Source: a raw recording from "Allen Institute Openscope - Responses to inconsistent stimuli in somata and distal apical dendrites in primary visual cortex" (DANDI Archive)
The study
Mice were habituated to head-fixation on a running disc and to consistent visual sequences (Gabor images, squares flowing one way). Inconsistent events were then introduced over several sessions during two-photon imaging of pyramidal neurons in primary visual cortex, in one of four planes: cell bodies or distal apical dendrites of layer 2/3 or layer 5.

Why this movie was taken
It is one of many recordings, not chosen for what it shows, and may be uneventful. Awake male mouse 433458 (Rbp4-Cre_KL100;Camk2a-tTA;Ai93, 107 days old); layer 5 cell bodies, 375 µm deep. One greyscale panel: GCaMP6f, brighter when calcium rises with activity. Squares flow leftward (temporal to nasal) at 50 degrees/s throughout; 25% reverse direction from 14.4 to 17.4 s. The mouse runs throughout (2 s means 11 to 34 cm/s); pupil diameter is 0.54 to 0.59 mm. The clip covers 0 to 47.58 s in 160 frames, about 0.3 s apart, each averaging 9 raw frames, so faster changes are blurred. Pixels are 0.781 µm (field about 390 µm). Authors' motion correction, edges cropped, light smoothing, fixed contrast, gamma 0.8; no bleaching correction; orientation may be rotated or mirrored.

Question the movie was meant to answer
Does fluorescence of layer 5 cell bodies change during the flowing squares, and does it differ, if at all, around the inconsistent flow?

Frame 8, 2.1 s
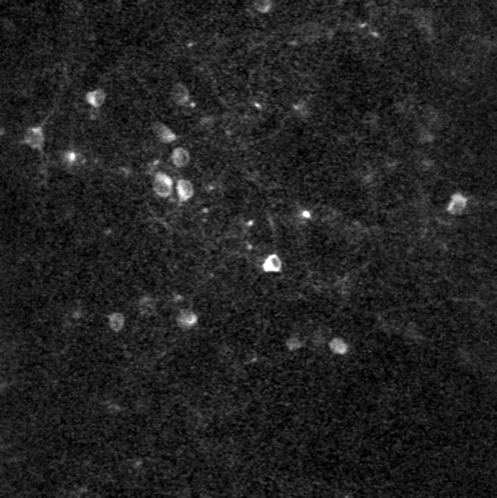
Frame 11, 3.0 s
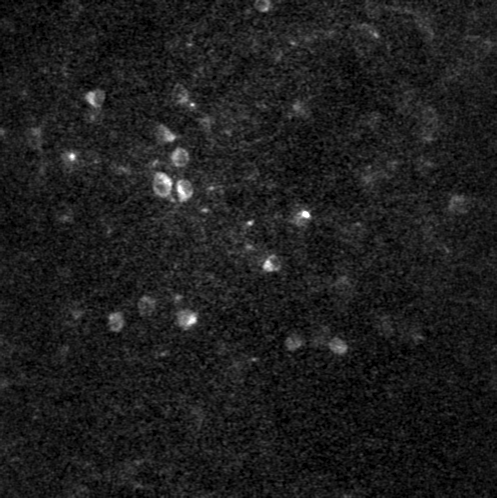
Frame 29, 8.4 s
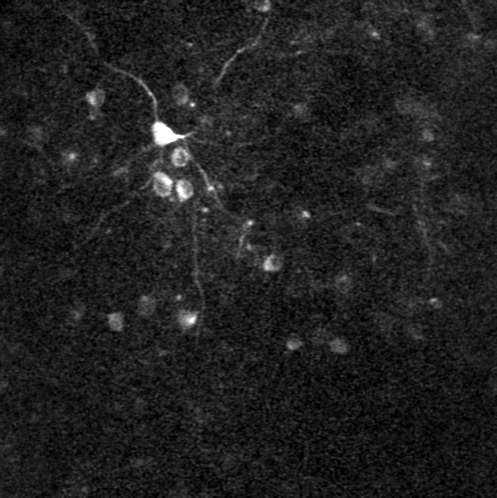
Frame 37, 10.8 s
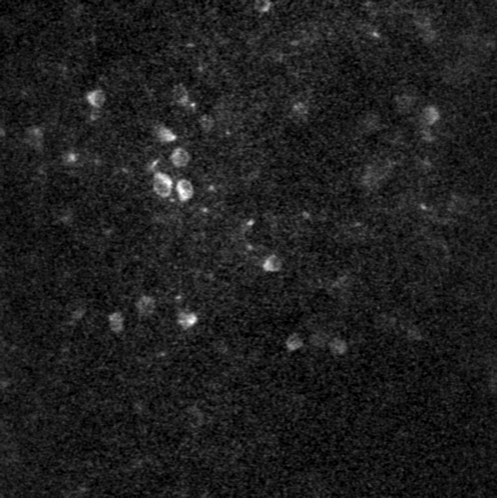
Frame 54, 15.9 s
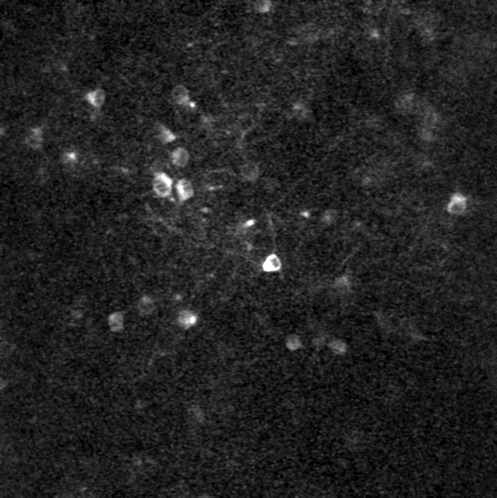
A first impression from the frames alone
The same three widely separated sources light together repeatedly. Seen: both edge somata are clear and the haloed trunk is bright at 2.1 s, at 22.4 s and again around 39.2 s. They span most of the 390 µm field and are often dim between these times. The far-edge soma and the trunk are also bright together at 12.0 and 26.0 s, with both active near 45.8 s. Counterexamples exist: the far-edge soma fires at 15.9 s while the trunk is modest, and the trunk fires alone at 6.6 and 32.6 s. The summary found that the number of co-active cells was no more than chance. That test does not ask whether the same identities recur. Inference: a selective ensemble sharing input is possible, as are common running drive and selection after the fact.

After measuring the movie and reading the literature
Distant layer 5 signals repeatedly brighten together
In one running mouse, two cell bodies on opposite sides of the view of visual cortex and a trunk-like spot between them brightened together five times in 48 seconds, about one being expected by chance, and one of the three pairings was seen again in both later recordings of that mouse.

Three tests that the idea of an ensemble needs could not be run: the full session, the positions of the squares, and the triplet on other days, where soma B is out of focus. A fourth, conserved correlation between cell bodies only, came out null with just 8 cells.

What is seen is real. Left soma A, right soma B and trunk C overlap 5 times in 48 s, out of 9 bouts of A, 9 of B and 15 of C. Two overlaps are clean (2.1 and 22.4 s). At 39 s A is at threshold, and C's rise is partly hidden by a crossing dendrite of another cell. The other two, at 9 and 12 s, are weak or loose. Each source also fires without the others.

Five is more than chance: 0.67 expected for circular shifts, 0.97 for small jitter. The moments are busy ones, but a null that keeps the population count of each bin still falls short (p 0.005 or less at three offsets). The triplet was picked by eye; 8 of 57,155 triplets score as high, against 0.3 in shuffles. With the three reported events removed the pairs remain correlated, two of them weakly (p 0.008-0.041). Image shift is below 0.3 px and stable somata stay flat. Averaging nine raw frames can make near misses look simultaneous, but cannot create transients in three places.

The better evidence is one pair. A and C were named before the later sessions were opened, match well there (patch r 0.94-0.97), and are correlated in both (0.44 and 0.24, p 0.007 each, after regression of running, pupil, motion, time and population), also while the mouse stands still. C is active at 12 of 16 A onsets over three sessions. This survives removal of any single event, and in both later sessions the count-preserving null; in the main movie it is marginal there (p 0.053, 0.039, 0.167).

Some structures are not separate cells: a thin line flashing with C is C's own dendrite, and spot Q may be another. C's soma was not found. For this reason I do not claim conserved network structure in general.

The best account is ordinary selective co-activation of layer 5 neurons in busy moments, through shared input. That the input is shared, and whether it is visual, internal or synaptic, is inference. The nearest paper opened, PMC8376248, shows stable ensembles in layer 2/3 visual cortex; what is left as new is one layer 5 pair in one mouse over six days. The source paper plots only a distribution of pairwise correlations.

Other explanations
1. Busy network moments without identity preference: triplet bins mostly have high population counts (8-18 against mean 8.5). For ABC the excess survives a count-preserving null, but A-C in the main movie hardly does (p 0.053, 0.039, 0.167), so this explains part of it. About 15%.
2. Running or arousal: 2 s correlations with running 0.21, 0.13, 0.19 and pupil 0.12, 0.03, 0.27; A-C holds after regression and while still. Regressors are 2 s means, so faster drive remains possible. About 8%.
3. Selection after the fact: chosen by eye, but top 8 of 57,155 against 0.3 in shuffles, pairs hold with the three events removed (AB p 0.041, BC 0.033), and A-C holds in sessions not used to choose it. About 10%.
4. One neuron seen at several places: shown for C and line P, joined by a traceable dendrite; possible for Q with C. C as a distant process of A is not formally excluded, as C's soma was not found, but A fires without C and C without A. Crossing dendrites also touch C. About 4%.
5. Motion, tilt, focus: sub-pixel shifts, stable somata flat, C is central. About 2%.
6. Epileptiform events: 0 of 11 Rbp4;Camk2a-tTA;Ai93 mice with intact conditionality; here about 11 of 71 sources are active at events. About 1%.
Squares crossing related receptive fields are one form of shared input, not testable here.
Processing: averaging 9 raw frames (0.3 s) blurs order and can make near misses look simultaneous, but cannot create separate transients at three places. A 48 s excerpt gives few events.

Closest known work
PMC8376248 (opened, passages) is nearest: coactive ensembles in mouse visual cortex exceed shuffles and about half or more persist, up to 46 days. Same: recurring identities, awake mice on a wheel. Differs: layer 2/3. Left as new: only a layer 5 instance, one pair in one mouse over six days.
PMC6974354 (opened, passages): strong soma-trunk-tuft coupling within single V1 layer 5 neurons; fits C with its branch P, not A with B.
PMC5604087 (opened, passages): epileptiform events in Ai93 lines, none in 11 Rbp4 mice with intact conditionality.
PMC10192216 (opened) and PMC10860604 (opened): source dataset and analysis; no ensemble identities found in what was read.
PMC10346858 and PMC11015011 (not opened, abstracts only): V1 ensembles defined by coactivity.

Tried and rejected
Conserved network as a general property: the all-source Mantel test (35 sources, r 0.24-0.30, p 0.0005; also beyond 200 px) includes dendrites that may belong to the same cells; with somata only it is null at low power, so the claim is dropped. Any-identity triplet excess in five movies (18/9/10/4/15 observed against 0.85/1.35/0.9/0.08/2.4) uses circular shifts only, so it is not read as ensembles.
A-C under the count-preserving null: marginal in main (p 0.053, 0.039, 0.167), passes in both later sessions.
C-Q: repeats after regression on day 111 (p 0.047), misses on day 113 (p 0.06); mixed under the count null (p 0.009-0.22).
B on other days: AB -0.07 and 0.08, BC -0.09 and 0.07, but B is out of plane, so neither support nor refutation.
Patch matching for P was weaker on other days (0.79, 0.77) so P was not used there.
Inconsistent flow as trigger: no triple overlap between 14.4 and 17.4 s; one trial only.
A MAD-based noise estimate hid C's events; replaced by frame-difference noise. Thresholds were set after seeing the traces.
Full-session test: impossible, only 48 s clips supplied.

